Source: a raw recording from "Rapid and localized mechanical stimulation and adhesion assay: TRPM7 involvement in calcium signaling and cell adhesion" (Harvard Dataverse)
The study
The authors vibrate a soft gel beside single human umbilical vein endothelial cells (HUVECs) and follow intracellular calcium, varying either the gel coating or expression of the channel TRPM7 by siRNA.

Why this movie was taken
It is one of many single-field recordings made to compare TRPM7 siRNA with non-targeting siRNA; this is the non-targeting control, electroporated 2 days earlier. It was not picked as an example and may be uneventful. Cells sit on fibronectin-coated 20 kPa polyacrylamide at 37 C. Left: DIC. Right: same field, YPet/ECFP ratio of the Cameleon sensor (higher = more calcium), log colour scale: blue <=1.5, cyan 2.0, green 2.7, yellow 3.7, red >=5. Brightness follows sensor fluorescence; colour in dim areas is unreliable. 40x widefield; pixel size about 0.4 µm (inferred). 40 unevenly spaced frames, 0-933 s: frames 1-5 every 30 s, then from frame 6 (227 s) every 5-10 s to 363 s, then every 30 s. One stimulus is logged between frames 5 and 6 (120-227 s), while imaging was paused: a glass probe 6 µm from the cell edge vibrated at about 207 Hz, then was lifted. The vibration is not filmed and the probe position is not logged. No bleach or drift correction.

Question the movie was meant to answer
Does the cell's calcium change after the gel beside it is vibrated, and if so where, when and for how long?

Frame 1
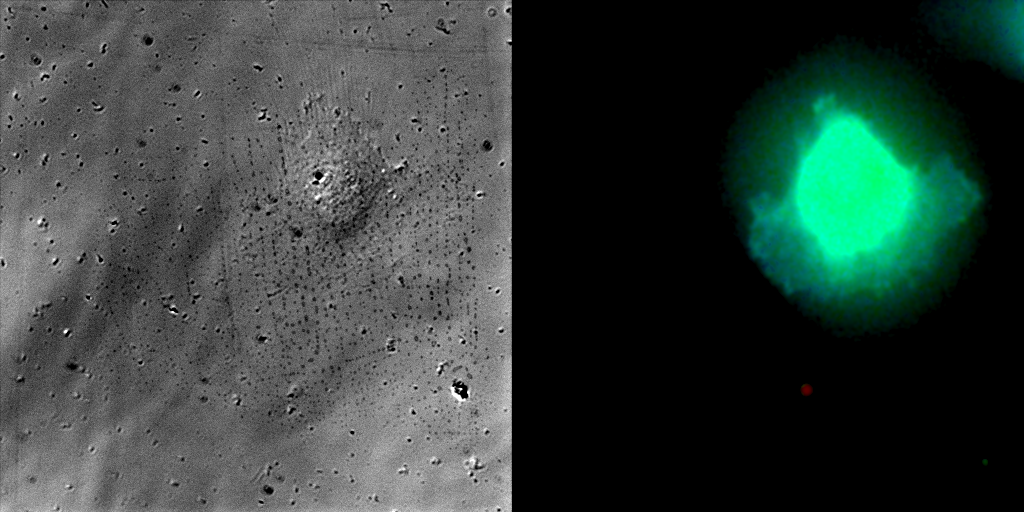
This single HUVEC is at rest before the stimulus, with cytosolic calcium low and nearly uniform. Its thick, granular centre, which holds the nucleus and most of the cytoplasm, reads a Cameleon ratio of roughly 2.2-2.3, slightly higher in the middle, with no hot spot or wave. The thin lamellae spreading to either side and beneath the body read about 2.1-2.2, but they contain so little sensor, under so much out-of-focus light from the tall body, that this difference is unreliable. A neighbour just enters the field at its corner, so the cell is isolated but not entirely alone.

Endothelial cells grip fibronectin through integrins and pull on the gel with actomyosin. The fine lines radiating from one margin are probably retraction fibres or strain in the gel surface. Pumps keep resting calcium near 100 nM in such cells; opening membrane channels or releasing ER stores through IP3 receptors raises it within seconds. Cameleon reports this because calcium-bound calmodulin folds the sensor, increasing FRET from ECFP to YPet.

The experiment asks whether vibration carried through the gel to these adhesions triggers such a rise. Non-targeting siRNA should leave TRPM7, a candidate mechanosensitive channel, intact. One frame cannot show whether the baseline is steady.

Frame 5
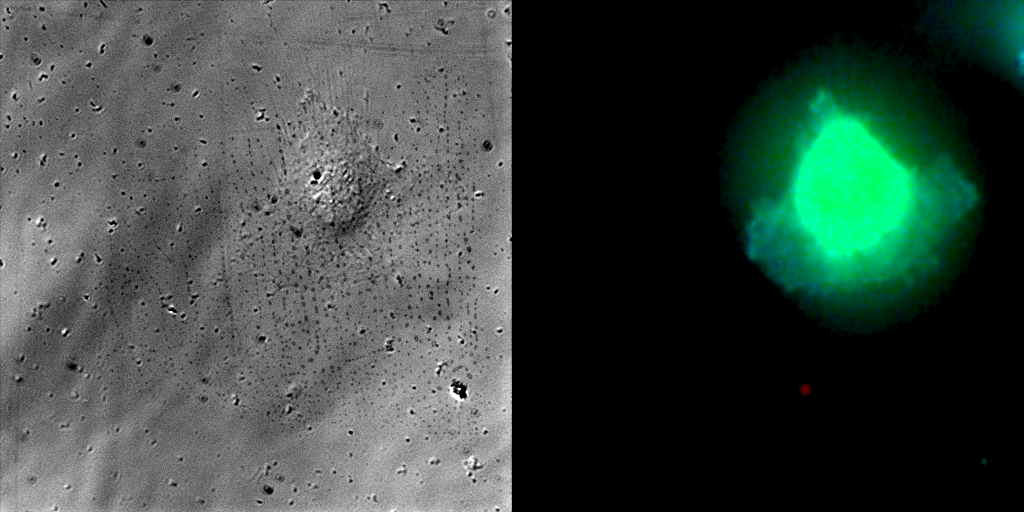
The cell stays at rest through the pre-stimulus baseline, with no calcium spike, wave or local hot spot. In the nucleus-containing body, the Cameleon ratio creeps up by only about 0.06, from 2.25 to 2.31. It does so gradually and across the whole body, without spreading from an edge. A channel opening or IP3 receptor release would usually give a steeper or more localised rise, so pumps are probably still balancing a small calcium leak. A slight true rise remains possible, but faster bleaching of ECFP than YPet, or a focus change, could produce the same drift. Any later response must exceed this slope.

The cell's edge is not quite still. Part of the lower margin, a faint arc beyond the body, draws inward by about 2-3 µm, and the nearby side lamella narrows slightly, while the rest of that margin holds its place. This is probably ordinary adhesion turnover and actin-driven retraction, and it means some withdrawal was under way before any vibration. The small projection at the upper end of the body also sharpens.

By the logged 30 s spacing, this fifth frame is really at about 120 s, the last before vibration.

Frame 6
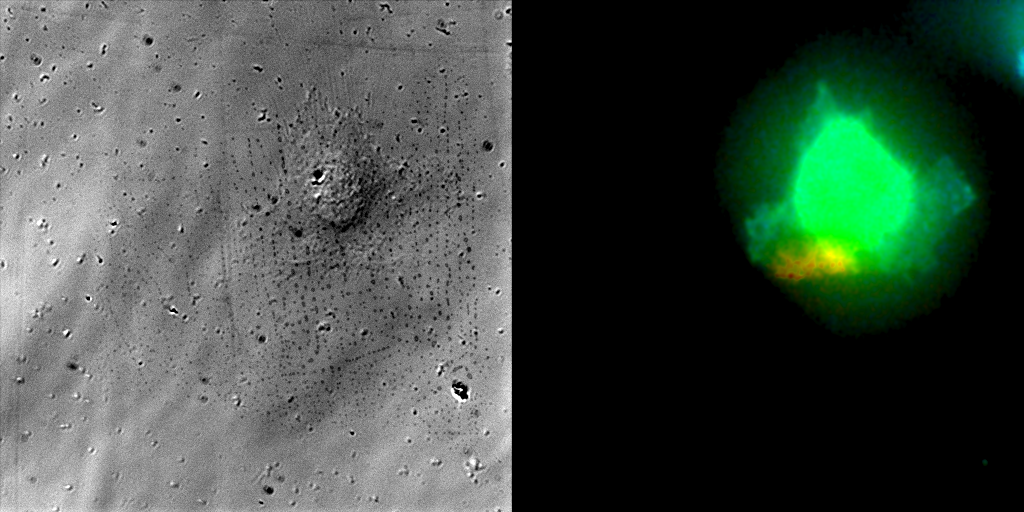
The cell now holds a strong, sharply local calcium elevation in the lamella at one lower edge of its body. The Cameleon ratio there reaches about 3.6-4, against about 2.2 before. The adjoining lower body reads about 2.8, and the rest of the nucleus-containing body 2.4-2.5, roughly 0.1-0.15 above its last baseline value, so a gradient already runs into the cell. The neighbour shows no rise. This sixth frame was logged at about 227 s, not 120 s, so it is the first after vibration, and the onset falls in the unfilmed pause.

The patch far exceeds the baseline drift and probably marks calcium entry near the vibrated adhesions, through stretch-sensitive channels or a small membrane wound. In earlier HUVEC work with this kind of stimulus, removing outside calcium abolished most responses (PMC3203865). Several specks on the gel beyond this lower edge have moved or vanished across the pause while others stayed put, so the probe probably worked on this side. TRPM7 involvement cannot be judged from one control cell.

The same lower lamella has also pulled in, by roughly 8-10 µm on the patch side, with a new crease along its margin. Calcium-driven actomyosin contraction or detachment by the probe could explain this. Lasting gel deformation is unlikely, because the specks that remain just beyond the margin have not shifted. Farther along, the margin was already drawing in, so not all of the withdrawal need be a response.

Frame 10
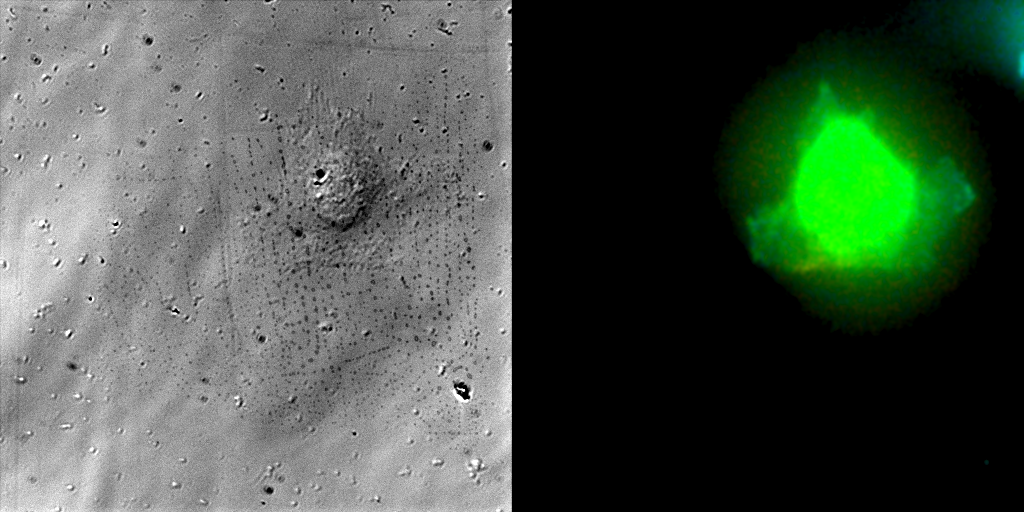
The cell's local calcium elevation peaks and then subsides in the lower lamella, while a weaker rise sweeps through the rest of the cell. All this takes only about 26 s by the logged times. The patch is still growing when filming resumes: from 227 to 232 s its high-calcium area enlarges by about 40% and its ratio climbs to roughly 3.8, so entry or release continued after the pause. It then falls to about 2.8, shrinking to a strip at the margin. The neighbouring side lamella rises to about 2.9 and largely falls back. The body rises in order from its lower side upward, the half-rise crossing its roughly 30 µm in about 10 s, and ends nearly uniform at about 2.7. The off-corner neighbour does not respond in step.

Buffered diffusion of calcium, and of the calcium-bound sensor, could give such a graded sweep. The far end of the thick body, however, gains as much as its middle, a large load for one thin lamella to supply. IP3-receptor release may therefore contribute, as in earlier HUVECs, where emptying the ER or blocking phospholipase C kept most responses local (PMC3203865). The rise and smooth decay over several frames also argue against a movement artefact. Influx has probably slowed, through channel closure or membrane resealing, letting pumps and dilution clear the lamella. The pulled-in lower margin does not re-extend; it creeps slightly farther inward.

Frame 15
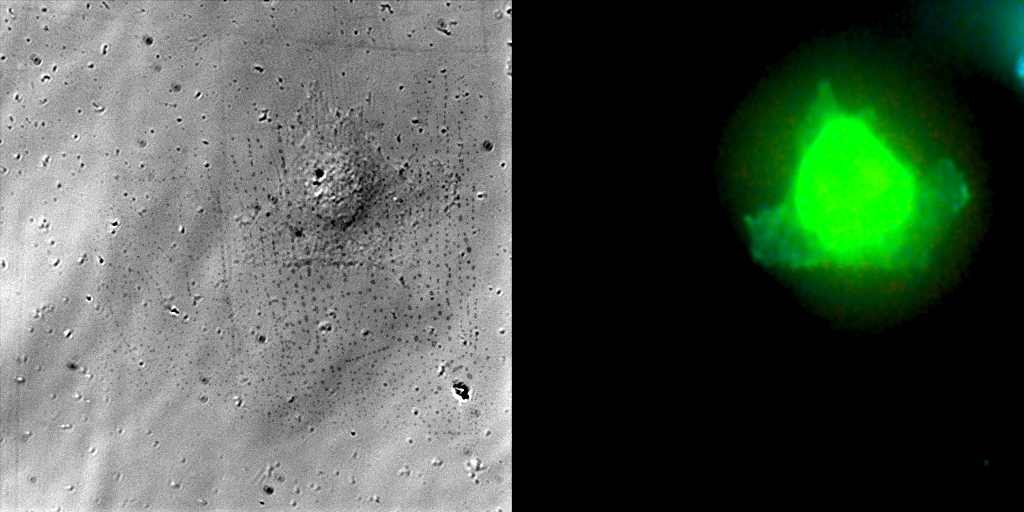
The cell has ended the sharp calcium peak in its lower lamella, but it stays modestly elevated throughout. By the logged times this takes about 50 s. The remaining strip at the lower margin fades over the first two or so frames, and the lamella there levels at a ratio near 2.5. The side lamellae sit at about 2.4 and 2.6, still roughly 0.3 above their own resting values, with no second spike or wave. This fits a brief, strong influx that has largely stopped.

The body reads about 2.75, roughly 0.45 above its last baseline value, and its faint maximum lies at its centre around the nucleus, where a slight maximum also lay at rest. Because lamellae and body have both levelled off, clearance has stalled across the cell and not only in the thick body, though up to half the light over the lamellae is glow from the body. Continued store-operated entry or a slow release from stores could balance the pumps. Bleaching is a poor explanation, since most of this rise came within half a minute of filming resuming.

The lower margin has not re-extended and draws in slightly more, so its retraction outlasts the local calcium peak. The opposite side lamella also draws its tip in slightly.

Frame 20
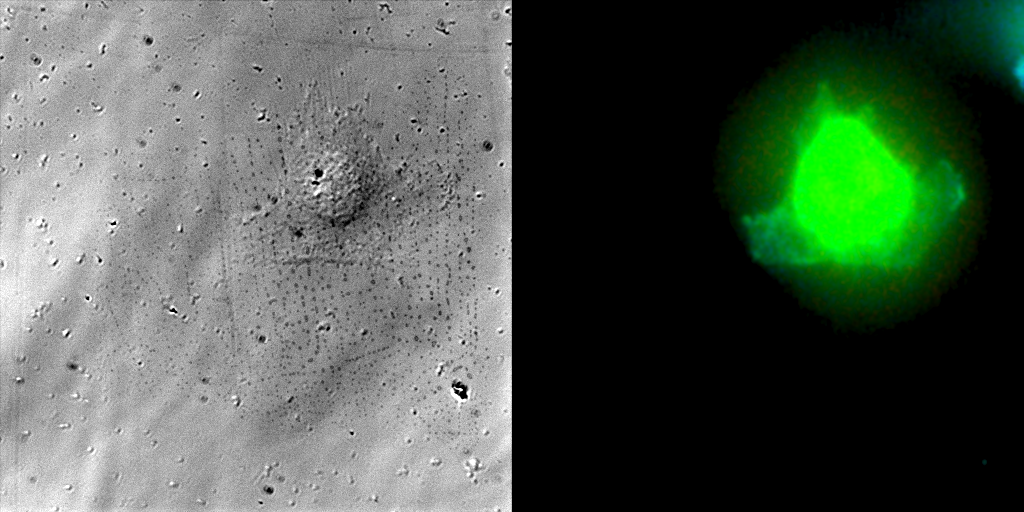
The cell has settled into a plateau after the stimulus. Over this interval, only about 50 s by the logged times, the nucleus-containing body stays near 2.75 and the lamellae near 2.4-2.6, all above their resting values. There is no second spike, wave or oscillation, so the strong local influx has not restarted and no regenerative IP3-receptor cycling is visible.

The faint maximum remains around the nucleus with no decline. Simple slow clearance should bring a continuing fall, so a small sustained entry, perhaps store-operated, is more likely to be balancing the pumps. Ratio drift could add a little to this, but not the whole elevation.

The lower margin keeps its straight crease and creeps inward by about another 1 µm, although the calcium peak there is over. Nearby specks on the gel hold their positions, so the cell edge is moving over the gel and the gel is not simply failing to relax. Released adhesions with continuing actomyosin tension along the edge could do this without high calcium. The opposite side lamella also draws its tip in slightly; the cell otherwise keeps its attachment.

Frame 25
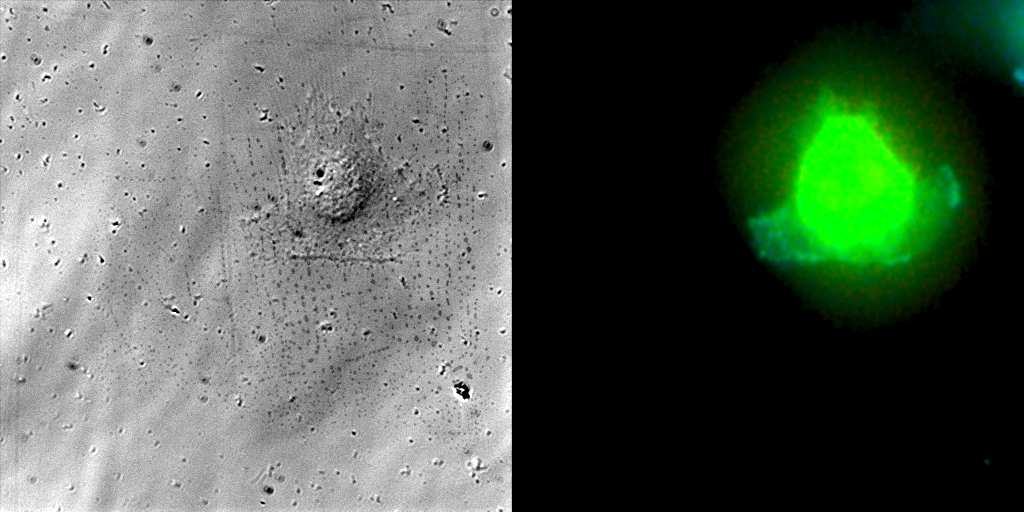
The cell holds its post-stimulus state, with no new calcium spike or wave. The logged spacing is now 30 s, so this interval really covers a little over two minutes. The nucleus-containing body drifts up from about 2.75 to a shallow maximum near 2.80 at 423 s and eases back to 2.76, with its faint maximum around the nucleus; the lamellae stay lower but above their resting values. Pumps normally clear a brief load within this time, so slow clearance becomes still less likely and a small sustained entry fits better. The last 0.05 of the climb could be ratio drift, especially as the off-corner neighbour also looks very slightly higher, but drift of that size would not explain the plateau.

The cell's edge keeps retracting. The lower margin creeps in by roughly another 1 µm and its crease becomes sharper and longer, while the opposite side lamella withdraws about 2 µm and narrows toward a thin rim. The upper projection shortens. Continued actomyosin tension along the lower edge could both straighten and pull it, although the body also looks crisper, so a focus shift may contribute to the sharper crease.

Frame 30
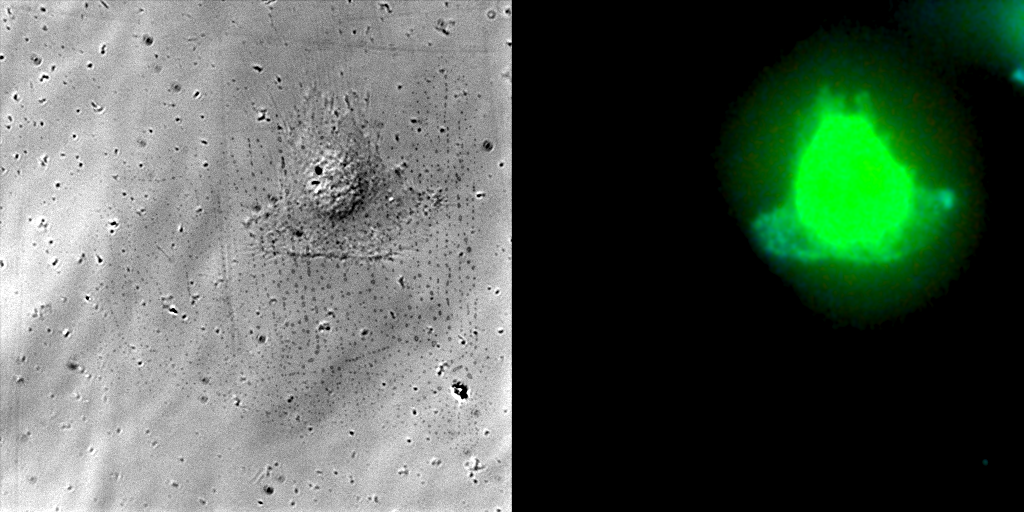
The cell is now slowly bringing its calcium down. The faint maximum around the nucleus fades, and the body's Cameleon ratio falls from about 2.76 to 2.62, mostly over the last three frames. The side lamellae fall with it. By the logged times this takes about 150 s, ending near 633 s. There is no new spike or wave.

A decline shared by body and lamellae suggests that pumps are at last outpacing a small residual entry, perhaps as store-operated channels close while the ER refills. The change is small, though, and a focus shift could contribute. The off-corner neighbour moves the other way, by less than 0.1, so a field-wide downward drift is unlikely, although it is too dim to be a firm control.

The side lamella opposite the patch keeps retracting, its thin rim folding into a compact knob, while the upper projection becomes two short prongs. The lamella on the patch side now begins to withdraw too, by about 2 µm. All this accompanies falling calcium, so local actin turnover and adhesion release probably drive it. The lower margin does not re-extend but slides in by about another 1 µm behind its straight crease.

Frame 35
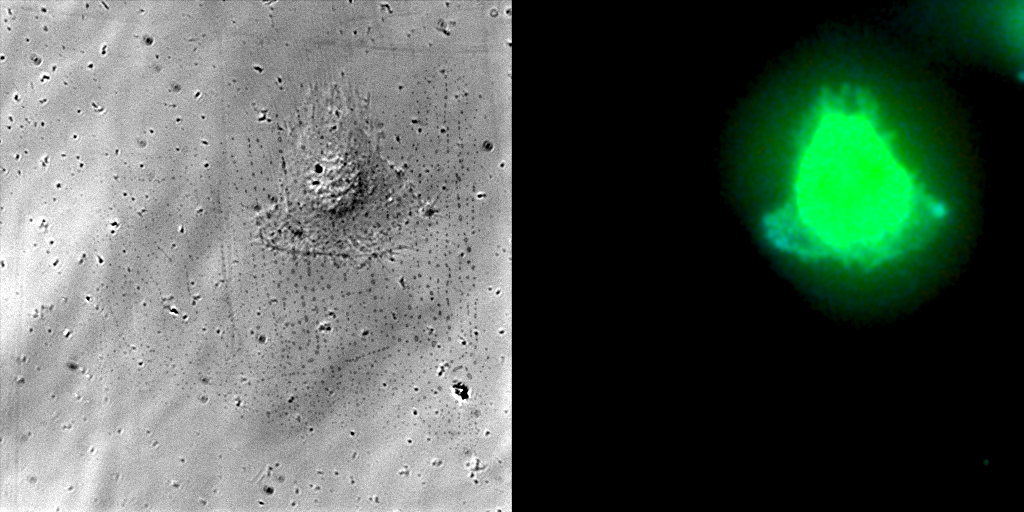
The cell is still easing its calcium down toward the pre-stimulus level while its lower margin starts to behave differently along its length. By the logged times, about 150 s pass, ending near 783 s. The Cameleon ratio in the nucleus-containing body drifts from about 2.62 to 2.47, gradually and without a new spike or wave. This continued fall supports pumps outpacing a shrinking residual entry, though slow sensor or focus drift could still shift so small a change. The neighbour does not fall with it, but is too dim to be decisive.

Beside the part that carried the calcium patch, the lower margin now puts out small bulges about 3 µm past its old line, and the crease there breaks up. Local actin polymerisation with weakening edge tension probably drives this. The patch side itself does not re-extend: its crease stays sharp, lengthens around the corner and slides in by about another 1 µm. Meanwhile both side lamellae draw inward by about 2-3 µm, one ending in a compact knob, and the upper end carries several short prongs. The cell is therefore redistributing its edges rather than simply spreading.

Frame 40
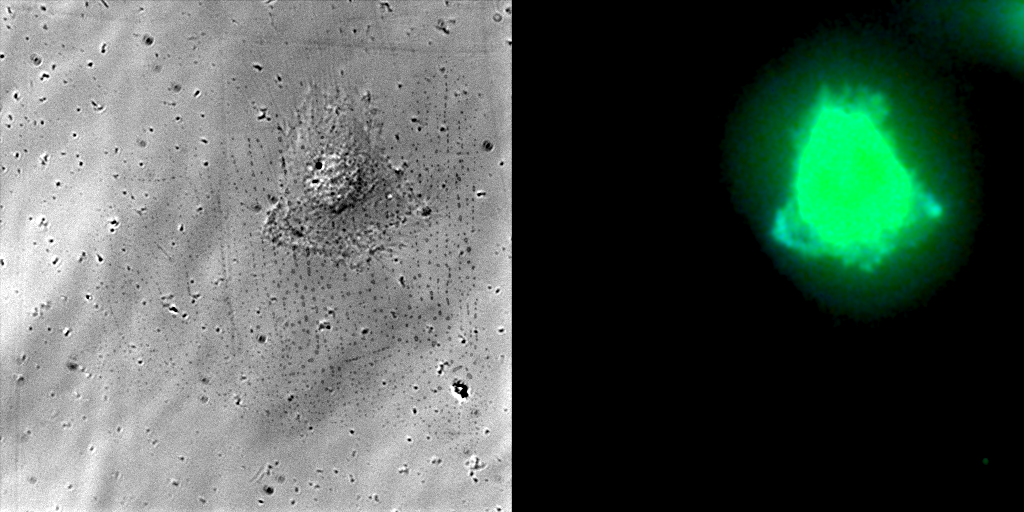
The cell has brought its calcium nearly back to the pre-stimulus level. Over about 150 s by the logged times, the Cameleon ratio in the body eases from 2.47 to 2.38, within about 0.1 of its resting 2.25-2.31, and it barely changes between the last two frames. There is no new spike or wave. Pumps have probably cleared most of the residual load, but the dim neighbour falls by a similar small amount here, so slow sensor or focus drift may contribute to this last step.

The side lamella with the broader, unknotted tip keeps pulling in, by 3-4 µm, condensing into a compact corner while its calcium reads low. The knob opposite barely moves. The lower margin keeps its small bulges beside the former patch, and the crease loses its straightness, probably as edge tension relaxes, but the patch side does not spread back out. The prongs at the upper end partly merge into a wider fringe, so edge remodelling outlasts the calcium response.

Overall, vibration was followed by a local lamellar rise that was still growing when filming resumed and cleared within about 45 s, and by a weaker elevation of the whole cell lasting minutes. One control cell cannot show TRPM7's role.

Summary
This single endothelial cell grips its fibronectin-coated gel through adhesions and keeps resting calcium low with pumps. The Cameleon ratio in its body crept only from about 2.25 to 2.31 over the first 120 s. Vibration fell in the unfilmed pause. When imaging resumed at 227 s, the lower lamella stood at about 3.6-4 and had pulled inward by 8-10 µm. The patch grew for about 5 s, then weakened while the body rose from its lower side upward to about 2.7 by 253 s. This pattern suggests local influx and buffered diffusion, with store release possible. The sharp lamellar peak was gone by about 273 s, but body and lamellae both stayed above rest. The body held 2.75-2.80 until about 513 s, then fell to 2.62 by 633 s, 2.47 by 783 s and 2.38 by 933 s. Meanwhile the lower margin kept creeping inward behind a straight crease, later bulging only beside the former patch; the side lamellae withdrew and the upper end built a fringe. Actin turnover and changing adhesion probably drove this remodelling.

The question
Partly answered. After vibration, calcium rose strongly in one lower lamella, then more weakly, by about 0.45 ratio units, across the body. The frames labelled 120-144 s (logged 227-232 s) show the patch growing; those labelled up to 263 s (logged 273 s) show it clear, within about 45 s of filming resuming. The body's rise lasted minutes and was nearly back to baseline by 933 s. Onset and total duration are missing because filming paused. The probe position is unlogged, but specks on the gel beyond this edge were displaced or lost across the pause while others stayed put, which suggests the probe worked on that side. Entry through channels cannot be distinguished from membrane injury. Other non-targeting recordings in the dataset include a cell with no visible change in body calcium after two stimuli and one with a whole-cell rise before any stimulus, so a single cell cannot prove that vibration caused this rise, and it says nothing about TRPM7.

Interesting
First, calcium stayed raised across the cell for about five minutes after the local peak had gone. Small store-operated entry or continuing store release could sustain it. Most of the 0.45 rise came within half a minute, too fast for bleaching, so confidence in the plateau is fair; its cause is a guess. In other HUVECs under gel vibration, whole-cell responses needed outside calcium, ER stores and phospholipase C (PMC3203865). A store-operated channel blocker, a nuclear-targeted sensor and unstimulated cells imaged identically would test this.

Second, the lower margin was not simply pulled in once. After the jump across the pause it slid in by roughly another 5 µm over 12 minutes with a straight edge, although the calcium peak lasted under a minute on film and specks just beyond it did not move. An actomyosin cable strung between remaining adhesions could do this. Part of this margin was already withdrawing before the stimulus, so vibration may have hastened an existing retraction. The movement is clear; the mechanism is a guess. Labelled actin and paxillin, with a myosin inhibitor, would test it.

Third, both side lamellae withdrew while the end opposite the stimulated margin broadened its fringe. The cell may be repolarising away from the stimulus, but new bulges on the lower margin beside the former patch do not fit neatly. Confidence is low, since spontaneous remodelling could look alike. Longer tracking of many cells with logged probe positions, against sham-probed cells, would show whether the direction is consistent.

